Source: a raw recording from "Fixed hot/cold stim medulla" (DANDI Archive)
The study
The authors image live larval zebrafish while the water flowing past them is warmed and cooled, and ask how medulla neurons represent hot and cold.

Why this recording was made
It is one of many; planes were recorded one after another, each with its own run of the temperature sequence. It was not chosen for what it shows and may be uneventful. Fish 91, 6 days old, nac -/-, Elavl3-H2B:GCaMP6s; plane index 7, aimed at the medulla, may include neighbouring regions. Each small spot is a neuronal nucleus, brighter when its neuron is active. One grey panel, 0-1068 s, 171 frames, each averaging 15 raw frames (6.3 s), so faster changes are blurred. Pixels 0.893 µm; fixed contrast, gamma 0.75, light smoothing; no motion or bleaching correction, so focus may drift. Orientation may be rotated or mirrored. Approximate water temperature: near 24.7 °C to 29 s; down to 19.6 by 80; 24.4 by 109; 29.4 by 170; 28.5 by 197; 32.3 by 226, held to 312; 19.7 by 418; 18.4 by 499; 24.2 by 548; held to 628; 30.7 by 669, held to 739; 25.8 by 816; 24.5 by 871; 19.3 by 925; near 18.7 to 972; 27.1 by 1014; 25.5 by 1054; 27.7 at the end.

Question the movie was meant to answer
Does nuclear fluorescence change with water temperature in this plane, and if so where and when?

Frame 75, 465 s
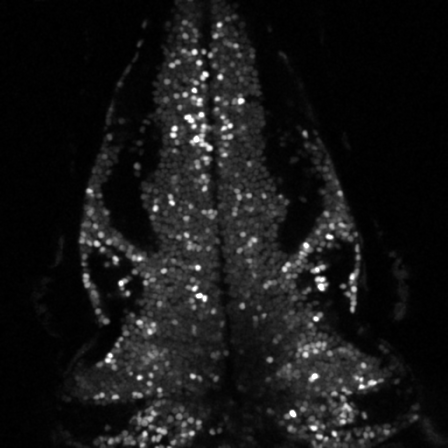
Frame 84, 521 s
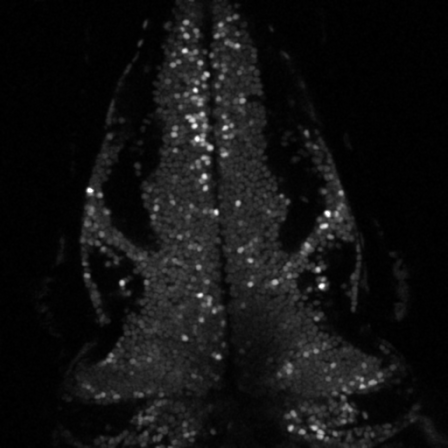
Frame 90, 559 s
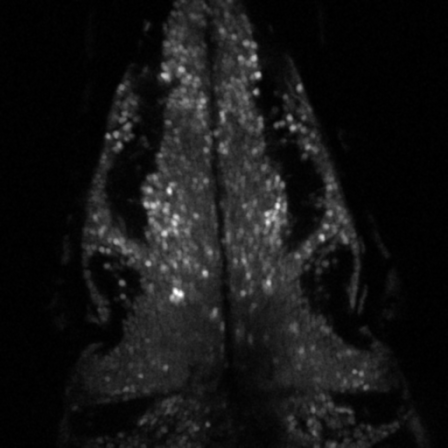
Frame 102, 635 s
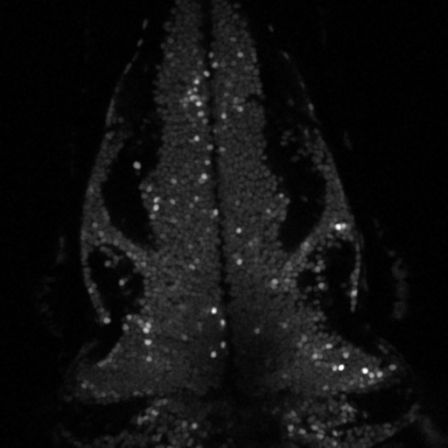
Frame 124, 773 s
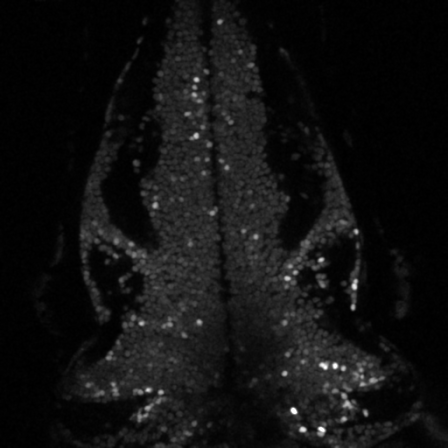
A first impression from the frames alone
Caudal-end cells join at a similar deep-cold temperature but with different delays. Seen: few caudal-end nuclei are bright at 452 s and many at 465 s; the same region goes from sparse at 942 s to dense at 974 s. The notes time the steps at 459 and 949 s. From the supplied temperatures both occur near 19 °C, but about 40 s and 25 s after fast cooling ended. The brief first cooling, which only reached 19.6 °C, shows no such caudal filling at 88-94 s. Inference: similar temperature with unequal delay favours a deep-cold level threshold over a fixed timer, although a leaky integrator or arousal remains possible. They lie toward the spinal cord, so descending motor suppression, posture or autonomic control are all candidate roles.

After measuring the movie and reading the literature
Hindbrain-end neurons switch on late in cold holds
In one plane of one young zebrafish, a group of neurons at the tail end of the hindbrain brightened together tens of seconds into both long cold periods, but many of the same cells also came on more weakly in 25 to 30 °C water, so a simple cold threshold does not explain them.

What could not be tested comes first: there is no tail, eye or heart record, no graded cold hold, and no second plane of exactly this tissue. The cause is therefore open.

What is seen: while a large population brightens during fast cooling and then fades over the hold, a smaller one comes on late. In plane 7 of fish 91 part of it lies at the caudal end of the medulla on both sides. In both long holds it joins largely within one 6.3 s frame, at 458 s and 948 s: 27 and then 18 of 79 caudal nuclei jump, against a shuffled 99% maximum of 12, with jump sizes matching across holds (r = 0.87). It is not one clean step: only 17 and 12 of 29 risers have their largest jump there, and the group had partly risen before.

Focus matters in this dataset. Frames with obvious focus jumps also pass the synchrony test. At the two events, however, silent caudal tissue keeps its texture (0.916 and 0.977; 0.28 for a true focus change), the image does not shift, and 92% of recruited nuclei were already visible. One bystander measure fell to 0.63 at frame 74, so a small focus part remains possible there. Averaging could merge joinings; it could not create brightening.

The proposed deep-cold threshold looked good because both steps fall at 19.0 °C and the first cooling stopped at 19.6 °C. But 74% of 27 core cells were also up at 19 s in 24.7 °C water, and 78% at 327-345 s in 30-28 °C water, at 0.39-0.49 of plateau size; the group mean was lower at 402-433 s in much colder water. These fractions are somewhat inflated by a poorly focused hot baseline, but the 327-345 s rise stands against frames of equal or better focus. A pure level detector fails; a cold gate on another drive does not. A fixed timer fails too (40 vs 23 s).

I favour a hindbrain state that sustained cold strengthens (45%), since 72 other nuclei rise and 35 fall in the same frame. A slow integrator is the main rival (28%), and plane 14, where caudal cells join gradually, favours it.

Late cells repeat in all three other fish 91 planes, strongly only in plane 14; the abrupt caudal step is shown only in the main movie. Fish 85 and 88 have a few late cells, none caudal, in different tissue.

No source paper was found. The nearest opened paper, PMC8996001, reports a delayed, variable hindbrain calcium surge at 11 °C. What is left as new is small: one caudal set, one plane, two holds, near 19 °C.

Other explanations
1. Slow integrator, or release as early cooling-driven cells adapt (about 28%). For: a large group fades during the hold in all 6 movies; plane 14 late cells dip in fast cooling and rise gradually; time below 20 °C before joining is about 44 and 31 s in the main movie; first cooling was too brief. Against: many cells step in one frame; warm recruitment. The late/early contrast in a check is partly made by the selection windows.
2. Deep-cold level threshold as proposed (about 15%). For: 19.0 °C at both steps; first cooling stopped at 19.6 °C; no full-size warm recruitment. Against: weaker recruitment of 74-78% of core cells in 24.7-30 °C water; half-rises in the other fish 91 planes at 18.3-19.4 °C; in fish 88 and 85 a few late cells rise well into a hold already flat near 18 °C. Those other-movie times are constrained by selection and are from different neurons. A threshold acting as a gate on something else is not excluded.
3. Focus or motion artefact (about 8%). For: focus drifts with temperature, plainly in plane 14; bystander 0.63; focus jumps give similar jump counts. Against: checks.
4. Fixed timer from the end of fast cooling (about 4%). Against: about 40 vs 23 s.

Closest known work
Nearest: PMC8996001 (opened at passages): gradual cooling to 11 °C in larval zebrafish gives a wide calcium surge in pretectum and hindbrain, onset variable across neurons (hindbrain mean 32 s, SD 28 s). Same: cold-evoked, delayed, cell-variable hindbrain calcium that falls on rewarming. Differs: much colder, a diffuse wave the authors link to failed calcium extrusion. Left as new: one caudal set joining together in two holds near 19 °C and weakly in warm water.
PMC12151342 (opened at passages): neurons with mixed thermal and motor selectivity. Same: fits a joint temperature/behaviour account. Differs: model predictions from earlier recordings; my keyword search found no medulla or cooling result in it.
PMC6134141 (opened at passages): medial glycinergic hindbrain stripe correlated with locomotion onset. Differs: visual drive, no temperature.
PMC12889612, PMC12265949 (not opened, abstracts): behavioural-state transitions reshape brainwide or hindbrain activity. Differs: futility, not cold.

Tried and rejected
- Focus or motion as the cause: mostly rejected, with doubt left at frame 74.
- Synchrony count as sufficient proof: rejected, because known focus-jump frames also pass the null.
- Strictly caudal event: rejected.
- My earlier reading that plane 14 repeats the abrupt step: withdrawn; it is gradual and its caudal synchrony was not counted.
- Pooled late-minus-early correlation between holds (0.21-0.69): not used alone, as fading cells dominate it; a check selects on one hold and tests on the other.
- Processing: 6.3 s averaging could merge several joinings into one step and hide brief movements, and fixed contrast clips the brightest cells (at most 0.27% of pixels in the frames sampled); neither would make cells brighten. Stills at 452 and 465 s would hide which frame it was. Raw frames and behaviour were not available.

